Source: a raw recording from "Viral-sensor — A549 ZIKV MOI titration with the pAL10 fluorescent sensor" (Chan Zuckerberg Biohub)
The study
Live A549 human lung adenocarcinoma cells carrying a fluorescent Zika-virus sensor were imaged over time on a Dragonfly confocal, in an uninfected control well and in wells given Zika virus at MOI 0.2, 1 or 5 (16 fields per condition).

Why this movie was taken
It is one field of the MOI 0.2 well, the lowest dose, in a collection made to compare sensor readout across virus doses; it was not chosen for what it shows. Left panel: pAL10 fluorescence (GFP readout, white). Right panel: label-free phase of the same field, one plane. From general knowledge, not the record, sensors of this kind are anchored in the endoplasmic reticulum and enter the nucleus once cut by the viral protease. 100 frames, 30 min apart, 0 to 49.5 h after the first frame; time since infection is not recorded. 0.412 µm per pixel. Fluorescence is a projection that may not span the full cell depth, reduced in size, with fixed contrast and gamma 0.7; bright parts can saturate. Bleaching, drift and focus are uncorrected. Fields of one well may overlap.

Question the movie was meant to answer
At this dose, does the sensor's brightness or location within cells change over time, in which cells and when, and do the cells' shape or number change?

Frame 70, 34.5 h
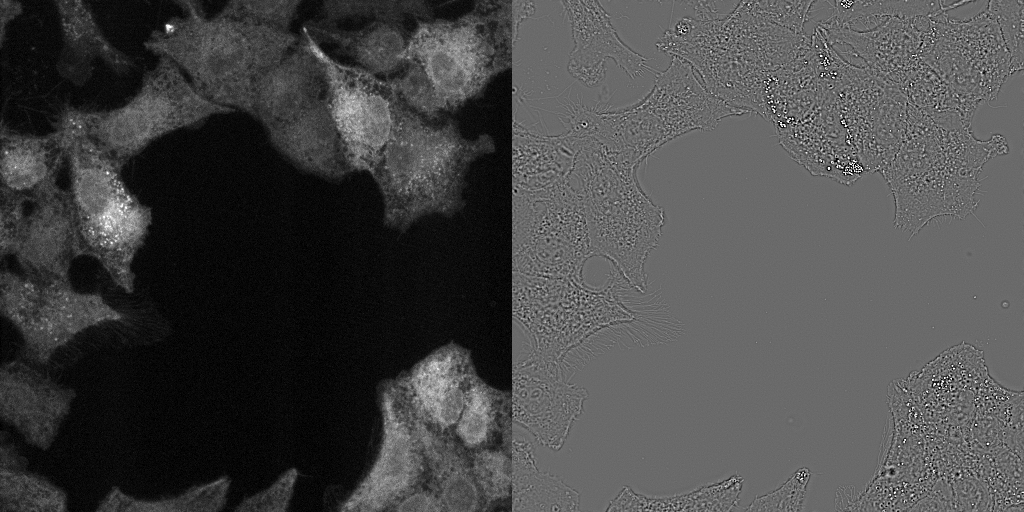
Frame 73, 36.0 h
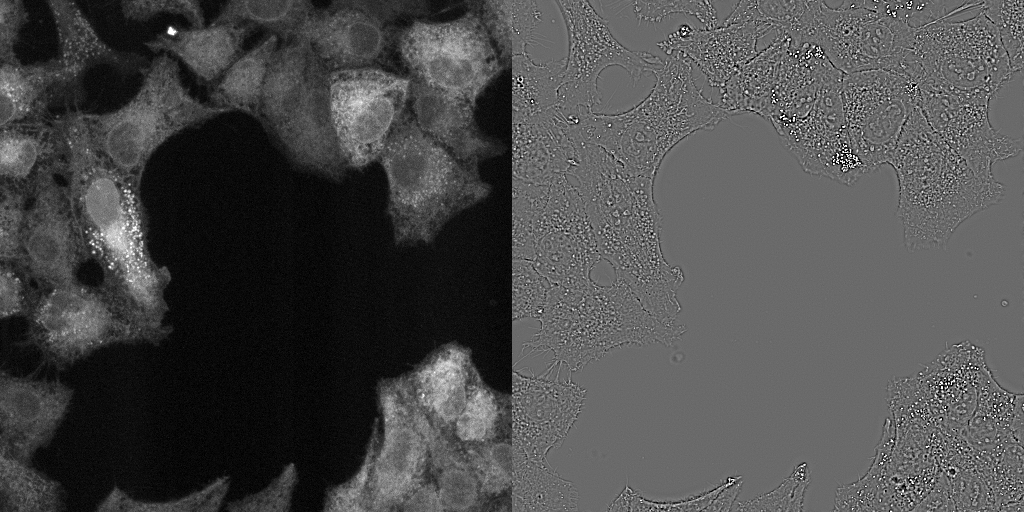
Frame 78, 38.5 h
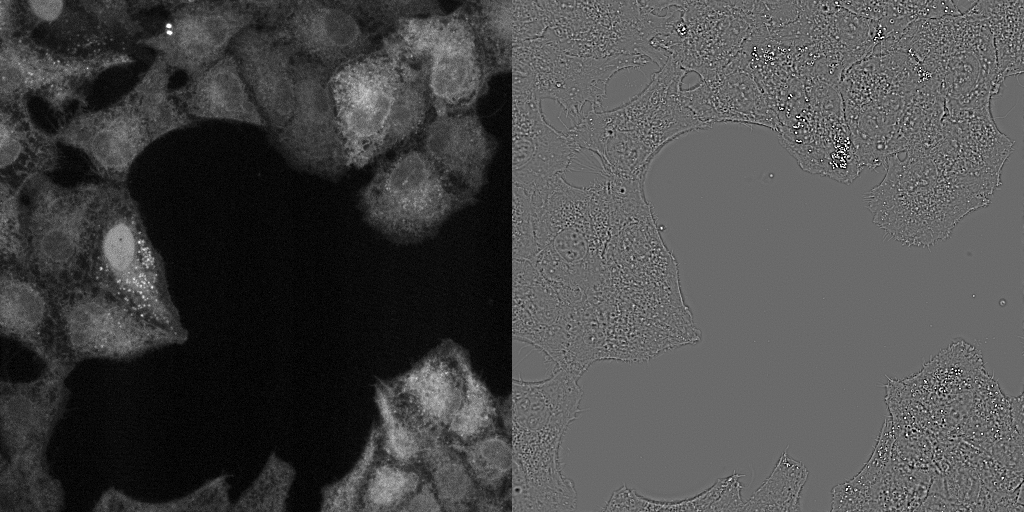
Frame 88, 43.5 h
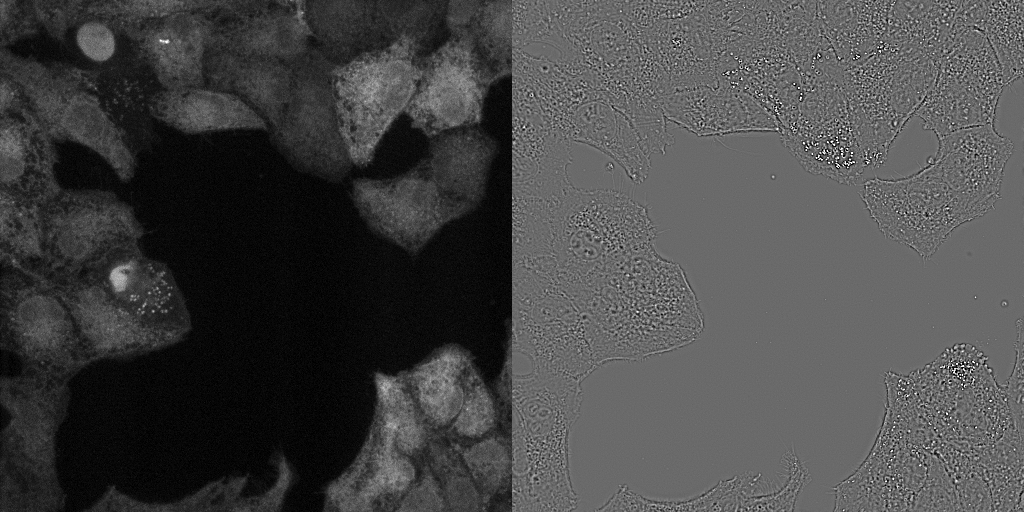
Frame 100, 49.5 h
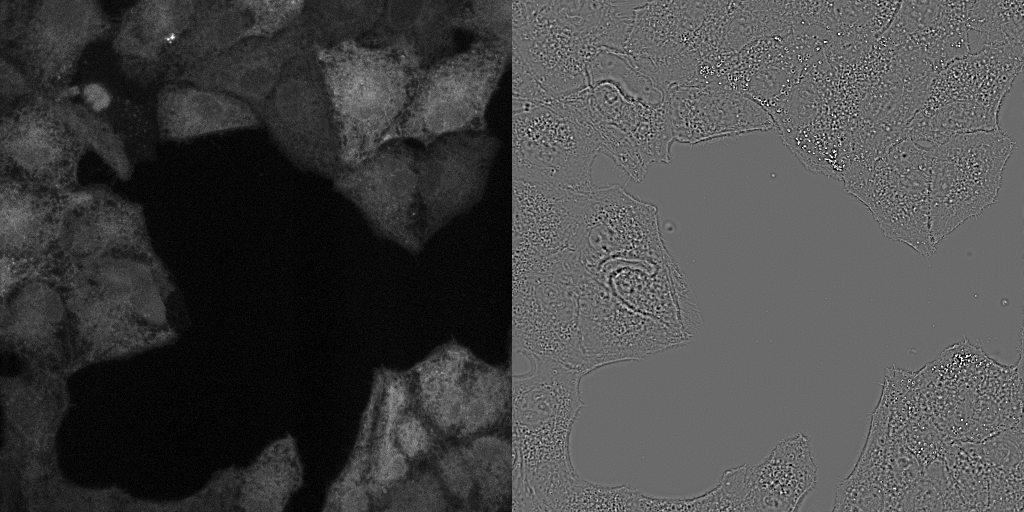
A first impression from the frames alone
A clear pocket opens beside each shrinking nucleus, with puncta kept to the other part of the first cell. Frames: a dark, granule-poor zone surrounds one side of the granular cell's nucleus by about 45-48 h, while its puncta stay in a separate cluster. Curved refractile edges form in phase at the same site, and a similar curved edge appears by the second converted nucleus late on. Inference: a swollen ER-derived vacuole, a replication-membrane compartment that excludes other organelles, or retraction and rounding could produce it. Recurrence in both converted cells suggests a defined late stage rather than an accident. Zika-associated ER vacuolation has been described elsewhere, but nothing here identifies the compartment.

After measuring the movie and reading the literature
Clear pockets beside nuclei in some infected cells
In five of 21 human lung cells counted late in four Zika-exposed fields, all with the sensor already in the nucleus, smooth clear pockets were seen between the nucleus with its gathered granules and the cell edge; whether the pockets lie inside the cell, and whether the virus causes them, was not tested.

What cannot be settled comes first. No membrane or ER marker, z-stack, infection stain or matched rounding-cell control is available, so whether the pockets lie inside the cell, and whether Zika causes them, is untested.

What is seen: A549 cells whose sensor has moved into the nucleus can develop a smooth pocket beside it. Both such cells here do. Neither has one at frame 88 (43.5 h); it is evident in the second cell by frames 91-92 and in the first by 93-94, and lasts to 49 h. In the second cell its texture is below nearly all same-shaped regions over cells; in the first the crescent is clear by eye but that statistic does not separate it, and its measured area does not grow.

The first cell's nucleus had mostly shrunk earlier, and its puncta already lay to one side. The pocket therefore starts neither change there. In the second cell nuclear shrinkage and opening coincide.

Each of three other infected movies has one cell with such pockets, two of them with several lobes around a compact granular body. By eye at frame 97 this makes 5 of 21 converted cells, but 3 of 19 outside this movie and 1 of 13 at MOI 1. A cell converted since about frame 60 still had none. This counts against a regular late stage. Two controls show open gaps but no such pocket in four phase frames each; automated screens were unusable. An unconverted cell with a clear skirt warns that rounding may mimic it.

Fluid-filled space inside an injured cell is my leading reading, at about even odds. Fluorescence is three to five times open medium, but in the second cell only about twice a nearby gap, and one box in the first showed no dimming against its own cytoplasm. A gap at the cell margin or a thin lamella remains possible.

The raw-data handling matters: the fluorescence projection may miss depth, neighbours' haze can fill a gap, and phase is one plane, so organelles above or below would be missed. These could mislead about inside versus outside; they are unlikely to make edges persisting across frames in two channels. At frame 100 the first cell's nuclear signal disappears; one frame cannot tell lysis from focus.

The record does not mention this. The nearest opened paper reports paraptosis-like vacuolization in Zika-infected myoblasts; the 2017 primary report was unavailable. What remains new is live timing in a few A549 cells: a probable new case of a known kind.

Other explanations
1. Extracellular gap, retraction space or fluid under a lifted edge (about 33%). For: B's outer edge coincides with the cell border; A's pocket flattens at frame 100; excess fluorescence could be haze. Against: dim rim outside A's crescent; separate lobes; B about twice a nearby gap.
2. Flat organelle-poor lamella or a clear surface bleb (about 14%). For: smooth and late; one phase plane cannot give height; in an A box at frame 99 the pocket was no dimmer than own cytoplasm (48.5 versus 47.4). Against: sharp edges on both sides.
3. The replication-membrane compartment itself (about 3%). Published ones are dense perinuclear ER clusters; the granular body by the kidney-shaped nucleus resembles that more.
4. Not infection-specific (overlaps all): an unconverted cell in 000002 has a granular centre with a clear skirt at frame 97.
Pure focus or display artefact: unlikely, as edges persist across many frames and two channels.

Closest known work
Nearest opened: PMC7508361 (passages), Zika in primary human myoblasts: caspase-independent, paraptosis-like vacuolization and nuclear alterations by EM at 48 h. Same: clear spaces late in infected cells. Differs: cell type, fixed EM. Left as new: only the live timing in A549 with a protease sensor, in a few cells. PMC9555206 (passages): vacuoles in 217/247 infected neural progenitors, citing ER-derived vacuoles in HeLa, fibroblasts and astrocytes; far more frequent, not A549. That 2017 report (PMC5470047) was NOT available; known through citation only. PMC13288479 (abstract; passages): Zika replication vesicles cluster on one side of the nucleus in A549; the passages retrieved showed no pocket. PMC9640912 and PMC12336820 (passages): protease reporters with nuclear translocation; no vacuole passage found. PMC10754076 (abstract only): perinuclear ER concentration.

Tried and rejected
Nucleus-seeded smooth-patch detector: found no smooth patch in frames with visible pockets. All-field detector: did catch part of B (for example 125 um2 at frame 99) but flagged many other patches and open gaps in every movie printed, its output being cut off before the MOI 1 and control lists. Edge-filtered version: 0 hits in the main movie despite visible pockets, 6 hits in one control that were open gaps, 0 in the other; one MOI 1 hit (frame 96, near 279,54) is an ambiguous smooth patch not counted. None of these gives a rate or a negative. Own-cytoplasm boxes: several fell on nucleus, neighbour or medium; A's usable box at 99 showed no dimming, B showed 23-25 in the pocket versus 35-39. Rejected: puncta exclusion beginning with the pocket; growth of A's pocket; nuclear shrinkage driven by the pocket in A. An earlier draft said both detectors missed the pockets; a check did not.

